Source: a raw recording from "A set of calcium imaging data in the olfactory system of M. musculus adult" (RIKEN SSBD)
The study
In vivo two-photon GCaMP imaging at several levels of the adult mouse olfactory system, comparing activity during nasal airflow (natural breathing, artificial sniffing or continuous flow) and during odors at several dilutions. Most recordings are narrow strips scanned at about 28 Hz to follow single sniff cycles.

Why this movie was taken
It is one recording of a dilution series, here amyl acetate 1:100000 with periodic airflow, one artificial sniff per 0.6 s (odor, dilution and airflow inferred from file labels, the sniff period also from the series' signals). It shows olfactory bulb mitral/tufted cells, inferred to be dendrites in glomeruli; GCaMP variant not recorded. Both panels show the same 509 x 24 µm strip, 0.66 µm per pixel. Top: gray fluorescence, lightly smoothed. Bottom: dF/F against the mean of 41-46 s, 4 µm blur; black no change, red +30%, yellow +80%, white +150% or more, blue -25%, cyan -50%. 188 frames, 0.106 s apart, each the mean of 3 scans, cover 41.0-60.8 s of 315 s. Stimulus times are not recorded; the first of six presentations is inferred at about 48 s from sampled trials of the series. No motion or bleaching correction; detector offset not subtracted. Not chosen for its content; it may be uneventful.

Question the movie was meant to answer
Does mitral/tufted fluorescence change during periodic airflow and around the inferred odor time, and if so where, when and in which direction?

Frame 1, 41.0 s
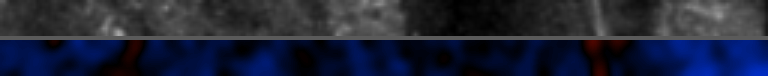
Mitral and tufted cells are the olfactory bulb's output neurons. Each usually sends an apical dendrite into one glomerulus, where its tuft receives glutamate from sensory axons sharing one receptor type, while periglomerular and short-axon cells shape that input. Spikes and synaptic drive let calcium into the tufts, and GCaMP brightens, lagging the electrical activity and decaying more slowly. Airflow alone can drive this circuit, since many olfactory sensory neurons are known to respond to mechanical pressure as well as odor. The experiment asks what artificial sniffs every 0.6 s do by themselves, and what dilute amyl acetate adds from about 48 s.

The strip probably crosses several glomeruli: patches of granular, GCaMP-bright neuropil are separated by a dim gap, perhaps periglomerular cell bodies or a vessel, and a thin bright process, possibly a dendrite, crosses near the gap. Before the inferred odor, calcium in most tufts sits modestly below its 41–46 s average, most clearly in the neuropil patch beyond that process, as expected if this moment falls in a trough between sniff-driven peaks. One frame cannot establish that rhythm. The slight increases along the process and by a few bright puncta may be local activity, but small tissue displacement would give the same sign at such sharp edges.

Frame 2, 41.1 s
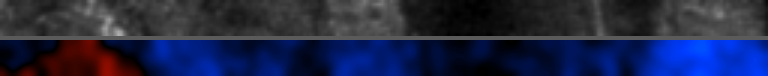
Mitral/tufted calcium signals now diverge along the strip. In the neuropil beyond the thin process, GCaMP fluorescence falls further, to roughly a quarter below its 41–46 s mean, while the tufts around the bright puncta at the opposite end turn from slightly below to slightly above theirs. The neuropil patches between them also fall, but only to about 12% below.

If these are separate glomeruli, their tufts could be at different phases of the sniff cycle: one clearing calcium after its last burst, the other beginning to fill. Glomeruli are known to receive sniff-locked input, and tufted and mitral cells to peak at different times in the cycle, even without odor [PMC7378796].

Tissue movement is a serious alternative. A short streak beside the puncta brightens and the process dims, as a small tilt of the bulb could produce. But the puncta, the process and the texture of the far patch stay in place, and a fall of about 12% in 0.1 s is not too fast for a quick GCaMP variant while calcium clears. Repetition every 0.6 s would not settle this by itself, because movement could also follow the airflow.

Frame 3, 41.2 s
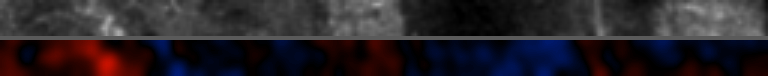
The tufts beyond the thin process are back close to their 41–46 s mean, so calcium entry has already replaced clearance there. The dip was not a one-frame event: these tufts were already falling at 41.0 s, reached their low at 41.1 s and are now refilling, as expected at the trough of a fast rhythm. A new sniff-driven burst can lift GCaMP this quickly, since calcium entry raises the signal faster than clearance lowers it. The process brightens along with the patch, which could mean shared sniff drive or a shared change of focus; neither structure moves sideways.

The middle neuropil beside the dim gap also turns from about 12% below its mean to slightly above, in step with the far tufts. The tufts around the bright puncta stay raised for a second frame, a little more strongly, so they entered their raised phase about one frame earlier than the rest. That order suits local calcium with its own sniff timing better than flicker, though a small tilt could produce it. The gap's weak fluorescence makes its small decrease unreliable.

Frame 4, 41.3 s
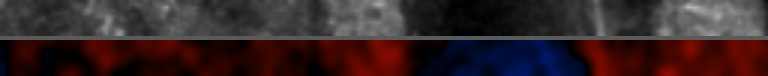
Calcium in the tufts now rises together along most of the strip. GCaMP climbs modestly, by about 10%, above its 41-46 s mean both in the middle neuropil beside the dim gap, which had begun rising a frame earlier, and in the neuropil beyond the thin process, with a weaker, patchier increase toward the puncta. Such broad, nearly synchronous filling is what one artificial sniff would probably produce if airflow drives sensory input to several glomeruli at once. It is the best candidate so far for a sniff-driven rise, though only repeats every 0.6 s would support that.

The tufts around the bright puncta are already falling back toward their mean. Having risen about one frame before the others, they now also decline first, so this end looks like an early member of the same cycle rather than an opposite one. The gap stays slightly below its mean, so the whole strip has not simply brightened, but its signal is too dim to suggest inhibition, and tissue shift may still contribute.

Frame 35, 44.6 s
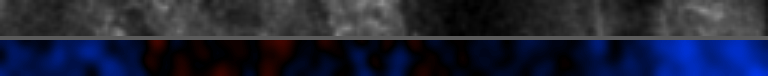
The mitral/tufted tufts keep a steady rhythm through these three seconds, still before the inferred odor. The far tufts fill and empty about every 0.6 s, peaking near 42.0, 42.6, 43.1, 43.8 and 44.4 s at 12-26% above their 41-46 s mean and sinking about 20% below it between. That is the inferred sniff period, so airflow alone probably drives this cycle; in other mice, most tufted cells also lock to the sniff without odor [PMC7378796].

The puncta end runs through the same cycle about 0.13 s ahead of the far tufts, while the middle and the neuropil next to the puncta trail by about 0.05-0.1 s. This fixed lag explains both pairings: at 41.1 s the puncta end was already rising while the far tufts were at their low, whereas at 44.6 s the puncta end is at its low while the far tufts are still falling. The lag fits glomeruli with their own sniff timing.

The thin process brightens with the far tufts but stays in place. The far patch keeps its fine texture as it dims, which favors calcium over loss of focus, although movement locked to airflow is not excluded. The dim neuropil by the process also rose briefly near 44.3 s.

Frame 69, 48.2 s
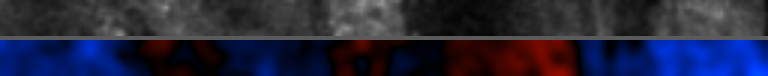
The tufts keep cycling at the sniff rhythm up to the inferred odor time, with no clear odor response yet. The far tufts still swing roughly 20% either side of their 41-46 s mean, except that two cycles are weak: near 46.8 and 47.9 s they rise only 3-5%. The puncta end still falls first and the far tufts follow, so both sink in the last frames, to about 11% and 19% below.

The dim neuropil between the gap and the thin process is raised again near 48.1 s, by roughly 20%, and is already falling by 48.2 s. Amyl acetate need not be the cause: the same patch rose as much at 46.6 s and less at 47.6 s, and more weakly at 44.3 s, before the inferred onset. These rises come less regularly than the sniff cycle, so they may be spontaneous or network-driven activity in a weakly fluorescent glomerulus, or slow movement. Its dim baseline makes small changes uncertain. I treated this region as part of the gap; its edge by the process probably contains active dendrites. The middle neuropil rose about 18% and is returning toward its mean, as in an ordinary sniff cycle.

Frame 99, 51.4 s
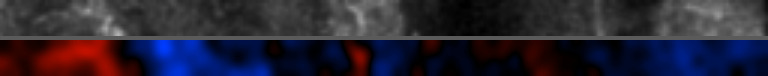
Mitral/tufted dendrites in at least two glomeruli have given a strong, brief response, almost certainly to amyl acetate. At 48.9 s, within one 0.1 s frame, GCaMP jumps in the middle neuropil and in the neuropil next to the puncta. It peaks near 49.1 s, at or beyond +150% in the first and about +120% in the second, falls back partway, and peaks again near 49.7 s. By 50.3 s both are close to baseline. Two peaks 0.6 s apart suggest two odor-laden sniffs. The sharp borders, with a weak response between them, fit separate receptor-specific glomeruli. Two dendrite-like processes beside the thin process also brighten by about 50-70% locally and fade.

The far tufts do the reverse: they keep their rhythm at a lower level, peaking below their mean and sinking to about 32% below at 49.5 s. Inhibition from activated glomeruli could do this; in other work, MT-cell suppression usually came with reduced glutamate input [PMC8059884]. By 50.4 s they rise above their mean again.

One branched process in the middle neuropil then stays 30-40% raised to the end of this interval while its surroundings return to baseline. A neighboring dark cell body does not change, so prolonged calcium in one dendrite is likelier than a new focal plane. The neuropil next to the puncta dips to about 16% below.

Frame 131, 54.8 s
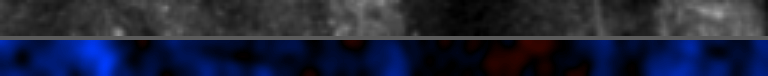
The odor-activated tufts have not rebounded; they now cycle around a lower level. From 52 s the middle neuropil and the neuropil next to the puncta average about 7-8% below their 41–46 s mean, whereas before the response they averaged zero. The far tufts and the puncta end have no such offset. Calcium after-suppression, from inhibition, weaker sensory input or a drained calcium load, would pick out the glomeruli that had just responded. General bleaching would not, though a small local focus change is possible.

The branched process in the middle neuropil stayed about 30-40% raised until 52.0 s and then faded within 0.4 s, with the same dark cell bodies still beside it. That is probably the end of prolonged firing or calcium entry in one mitral or tufted cell.

Sniff-locked cycling continues. The far tufts sit 12-23% above their mean for about 0.3 s, then drop below it. Fall rates like this also occurred as the odor response emptied, so calcium clearance can explain them without loss of focus. The puncta end again leads, declining from slightly raised to about 12% low over 0.4 s. The neuropil next to the puncta briefly climbs to near its mean before dipping. No second odor-like response appears.

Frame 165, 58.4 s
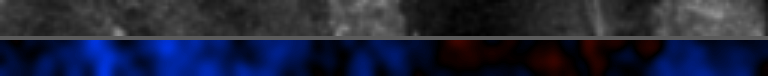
The glomeruli that responded to amyl acetate are still recovering, while the sniff rhythm continues elsewhere. The neuropil next to the puncta averages about 9% below its 41–46 s mean and the middle neuropil about 5% below, though both touch or pass their means at some sniff peaks. In the last frames the first is 8-15% low. The far tufts and the puncta end keep their earlier average and amplitude, so general bleaching cannot account for it. Lingering inhibition, adapted sensory input or a slow local focus change remain possible.

The far tufts rise about every 0.6 s to 15-25% above their mean and sink to about 20% below. The puncta end leads them by about 0.13 s, as before the odor, and drops from about 11% raised to about 9% low. This constant order is what sniff-locked input with glomerulus-specific timing would give. The thin process brightens with the far tufts without moving; it may share their sniff drive, and movement locked to airflow is still not excluded. The dim neuropil by the process is only patchily raised. No new odor response appears.

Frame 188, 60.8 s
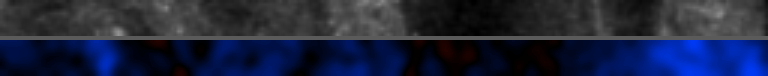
About 12 s after the odor-like response, the dim neuropil between the gap and the thin process shows a clear calcium-like transient. It rises within about 0.2 s to a peak near 60.4 s, about 34% above its 41-46 s mean across the patch and nearer 50% at its brightest, then declines stepwise to baseline over 0.4 s. The far tufts are still refilling when it peaks and reach their own high one frame later, so a shared loss of focus does not explain it well. This is the largest rise of this patch in the recording, but the patch also rose before the odor, so it is probably spontaneous or network activity rather than a delayed odor response. Its low baseline keeps confidence modest.

The far tufts then fall from about 18% above to 18% below their mean, as in other sniff cycles. The neuropil next to the puncta and the middle neuropil peak a little later, again as before. Near 60.1 s both reached 12-14% above their means, so the tufts that responded to amyl acetate have nearly recovered and their after-suppression is lifting. That argues against bleaching.

The strip ends with sniff-locked cycling and no second odor response.

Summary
Mitral and tufted cells collect sensory input through dendritic tufts in glomeruli; local inhibition shapes their response, and GCaMP reports the resulting calcium. From 41.0 s most of the strip cycles every 0.60 s, matching the inferred sniff. The far tufts, beyond the thin process, swing about 20% either side of their 41–46 s mean; the puncta end leads them by about 0.13 s, and the patches between trail slightly. The tufts keep their position and the far patch keeps its texture as it dims, which favors airflow-driven calcium over loss of focus.

At 48.9 s two neuropil patches respond abruptly: the middle one to at least +150%, the one next to the puncta to about +120%. Each peaks twice, near 49.1 and 49.7 s, one sniff apart, and is back near baseline by 50.3 s. Two processes beside the thin process join in. The far tufts are suppressed meanwhile, to about 32% below their mean. Afterwards one dendrite-like process in the middle patch stays raised until 52 s, and both responding patches run 5-9% low for several seconds before nearly recovering by 60 s.

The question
Yes. Before the odor, fluorescence in most tufts rises and falls with each 0.6 s airflow cycle. Around the inferred odor time, it increases strongly in two glomerular patches and falls in the far tufts, from 48.9 to about 50.3 s, then airflow cycling continues alone. The size, sharp borders, sniff-locked double peak and timing make amyl acetate the likely cause, but valve times are not recorded and only one presentation is seen. For the smaller airflow cycle, movement locked to airflow cannot be fully excluded.

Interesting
1. Excitation and suppression coincide: two patches more than double while the far tufts lose about a third of their fluorescence but keep a reduced rhythm. In other mice, suppression grew with excitation in some glomeruli [PMC11908152]; elsewhere, MT-cell suppression nearly always came with reduced glutamate input [PMC8059884]. Lateral inhibition and weaker sensory drive are both possible. Image glutamate and calcium together across all six presentations and dilutions.

2. The airflow cycle has a fixed order along the strip before and after the odor, with the puncta end about 0.13 s ahead. Glomerulus-specific sniff timing is likely. Stop the airflow, and add a calcium-insensitive fluorophore, to remove the remaining doubt about movement.

3. One branched process outlasts the glomerular response by nearly 2 s, then fades within 0.4 s, while the patches around it sink below baseline. One cell may fire on while the others are silenced. Trace it to its cell body and test whether it repeats.

4. The dim neuropil by the process rises irregularly (44.3, 46.6, 48.1, 60.4 s), before and after the odor. It may be spontaneously active or moving; its weak baseline keeps confidence low. Subtract detector offset and compare with breathing.

